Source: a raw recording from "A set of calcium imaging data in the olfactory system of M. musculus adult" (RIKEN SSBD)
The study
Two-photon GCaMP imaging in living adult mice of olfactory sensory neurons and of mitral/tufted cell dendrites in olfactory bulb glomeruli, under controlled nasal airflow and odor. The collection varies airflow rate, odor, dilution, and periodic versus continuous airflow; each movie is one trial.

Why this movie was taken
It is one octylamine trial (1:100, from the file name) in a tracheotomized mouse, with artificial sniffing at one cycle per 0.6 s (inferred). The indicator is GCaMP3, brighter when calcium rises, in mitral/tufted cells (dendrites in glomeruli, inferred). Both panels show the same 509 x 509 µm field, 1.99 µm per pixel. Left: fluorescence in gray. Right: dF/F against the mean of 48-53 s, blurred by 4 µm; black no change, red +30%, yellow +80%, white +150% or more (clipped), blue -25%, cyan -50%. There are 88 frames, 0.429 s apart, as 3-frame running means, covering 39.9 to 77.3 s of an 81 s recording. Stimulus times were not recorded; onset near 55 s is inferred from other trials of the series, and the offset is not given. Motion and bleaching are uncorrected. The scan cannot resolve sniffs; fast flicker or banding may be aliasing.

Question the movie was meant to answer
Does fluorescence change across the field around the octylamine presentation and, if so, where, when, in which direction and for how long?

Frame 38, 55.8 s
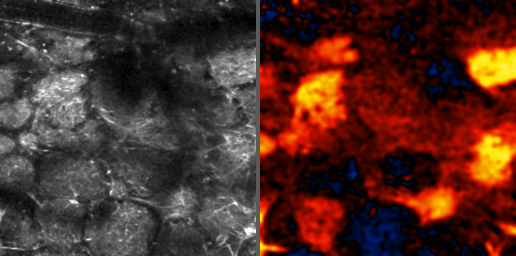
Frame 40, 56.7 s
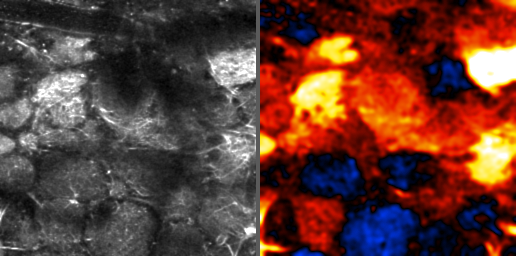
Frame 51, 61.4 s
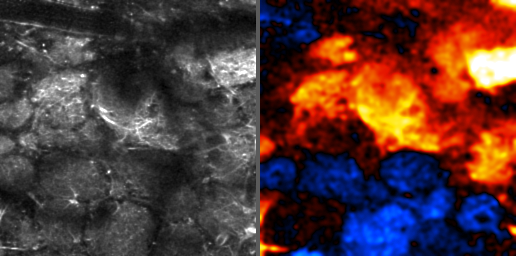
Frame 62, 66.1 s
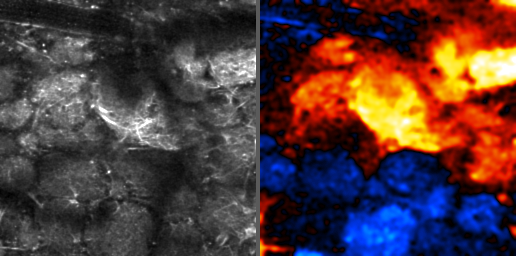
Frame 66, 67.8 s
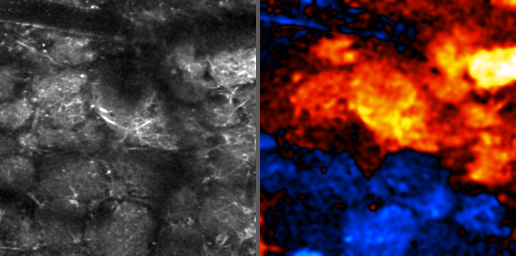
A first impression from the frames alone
The compartment most often active before odor is first suppressed, then slowly excited as two separate lobes. Seen: the region that flares at 39.9, 44.6-45.1 and 53.7 s dips at 55.8-56.7 s, returns to reference by about 58 s and climbs to 70-75% by 66 s. It splits into a heart-shaped upper lobe, which becomes stronger, and a rounder lower lobe, with a narrow gap toward the strongest glomerulus. Inference: fast lateral inhibition or loss of airflow-driven input is later overtaken by slow excitation, and the lobes may be two glomeruli or two tuft subdomains. A suppression-then-excitation sequence next to the most active neighbor would be a useful test of how inhibition delays weaker channels.

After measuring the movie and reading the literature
A restless smell-map patch brightens late, perhaps dimming first
In one recording from a mouse's smell center, one patch of nerve-cell branches brightened about four seconds later than its bright neighbor when octylamine arrived, and part of it seemed to dim slightly first.

The cause of this sequence cannot be tested here: there is one trial, no repeat, no sensory-terminal imaging and no drug. What can be tested is whether the sequence exists, and only part of it is firm.

At octylamine onset most responding compartments brighten at once. One patch about 90 µm across, beside the strongest right-hand glomerulus, does not. It was restless before the odor: its relative fluctuations give the highest peak in the field, although another spot nearly equals it, leads on a coarser grid, and in absolute fluorescence the patch ranks fourth of 16 peaks.

The late rise is firm. Of 80 responding tiles, 6 reach half height after 59 s, and all 6 lie in this patch. Fast glomeruli do so at 55.8 s and the central compartment at 57.1 s. Light from the strong glomerulus cannot explain it, since that fades meanwhile (r -0.93), nor can light from the central compartment, because the tissue between stays dim.

The dip is weaker. The upper part falls to -8% (gray -13%) and recovers by about 57 s. That fall (0.101) exceeds the largest spontaneous one (0.072), and no pre-odor window of 11 is lower. But the lower part, and a region drawn only from earlier flares, stay within their spontaneous range. Only one of three dipping tiles passes its own test. In its favor, the negative patch is compact, lies in tissue that is already brightening, and coincides with suppression elsewhere: 19 of 196 tiles fall beyond their own range at onset, of which this is the only one that later brightens strongly. A chance trough after the 53.7 s flare remains a serious rival. The running mean would blur the dip, not create it; the missing first 39.9 s could hide deeper spontaneous troughs.

The 'two lobes' are doubtful. The profile is a step with a shallow notch, and the parts fluctuate together before (0.89) and during odor (0.97). One unevenly lit glomerulus would do.

Local inhibition, reduced sensory drive and slow odor build-up all fit. The neighbor's opposite course is not evidence of release, since the central compartment also rises slowly without a dip.

The record holds no paper text and the source was not found. The nearest paper opened, PMC8059884, already describes slow facilitating, suppressive and biphasic signals in such glomeruli, with glutamate input usually sharing the time course. A preprint, PMC11908152, describes glomeruli that pass from suppression to excitation as concentration grows. What is left is one example of a known class, worth checking in the other octylamine trials.

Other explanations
1. Spontaneous trough plus delayed excitation, about 30%. For: a flare at 53.7 s precedes the dip, and an earlier flare was followed about 2 s later by a trough of -3%; lower lobe and flare-defined ROI stay within spontaneous range. Against: the upper lobe goes below all 11 pre-odor windows, and light scattered from rising neighbors should make the true dip deeper (inference).

2. Reduced drive from sensory neurons (suppression, antagonism, airflow change). For: restless bright tiles tended to fall more at onset (Spearman -0.44, 149 tiles that are not independent); suppressed M/T calcium rarely occurs with excited glutamate input in the nearest paper. Untested here. Not separable from local inhibition.

3. Odor build-up in the nose moving the unit from suppressed to excited, about 10-15%. A decreasing-then-increasing concentration response exists; three fast glomeruli half-rise at 55.8 s, but a slow tail is not excluded.

4. Scattered light from the strong glomerulus (r -0.93) or the central compartment (r 0.92 but a dim strip lies between): rejected for the rise.

5. Motion or scan-line undershoot, under 5%: drift at most 0.2 px; the same rows at x 120-155 read +12 to +19% in f39-41.

6. One unevenly lit glomerulus, two glomeruli or two tuft domains: not separable; across-lobe correlation 0.76-0.91, within upper lobe 0.86-0.93.

7. Processing. The 3-frame running mean blurs the dip and cannot by itself make a negative value from rising data. The 48-53 s baseline is a quiet spell, so it makes dips look smaller, not larger (drop against all pre-odor frames -0.092). The excerpt omits the first 39.9 s, so rarer, deeper spontaneous troughs may be missed. Color clipping affects the neighbor, not the patch.

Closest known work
Nearest: PMC8059884 (Moran et al. 2021, passages opened). Same: M/T glomerular tufts in tracheotomized anesthetized mice; facilitating slow rises, suppressive and biphasic responses (3.5% of glomerulus-odor pairs, glutamate), and glutamate input usually matches calcium. Different: odor lasted 2-8 s, not about 12 s (inferred). Left as new: only the co-occurrence, in one patch, of high pre-odor activity, a marginal dip and a late rise beside the strongest responder; not seen in the passages read.

PMC11908152 (preprint, passages opened). Same: M/T glomeruli that pass from suppression to excitation. Different: across concentrations, not within one presentation; awake mice.

PMC7335155 (passages opened): sensory-neuron antagonism; inhibitory responses mentioned, no such time course.

PMC3610170 (passages opened): M/T GCaMP2 dynamics; no matching sequence in the passages read.

PMC6367436 and PMC8578712: abstracts only. PMC6474342 (Economo 2016) could not be opened.

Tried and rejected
Motion, saturation and repeated frames. Scatter from the strong neighbor and the central compartment, and scan-line undershoot. An ROI defined only by the flares, and a field-wide tile count, both of which weakened the dip. Sniff aliasing: most pre-odor power lies at 0.13-0.20 Hz, while a 0.6 s sniff sampled every 0.429 s would alias near 0.67 Hz (inference), so the flares are not simple aliases if 0.6 s is right. Independence of the two lobes: not supported.

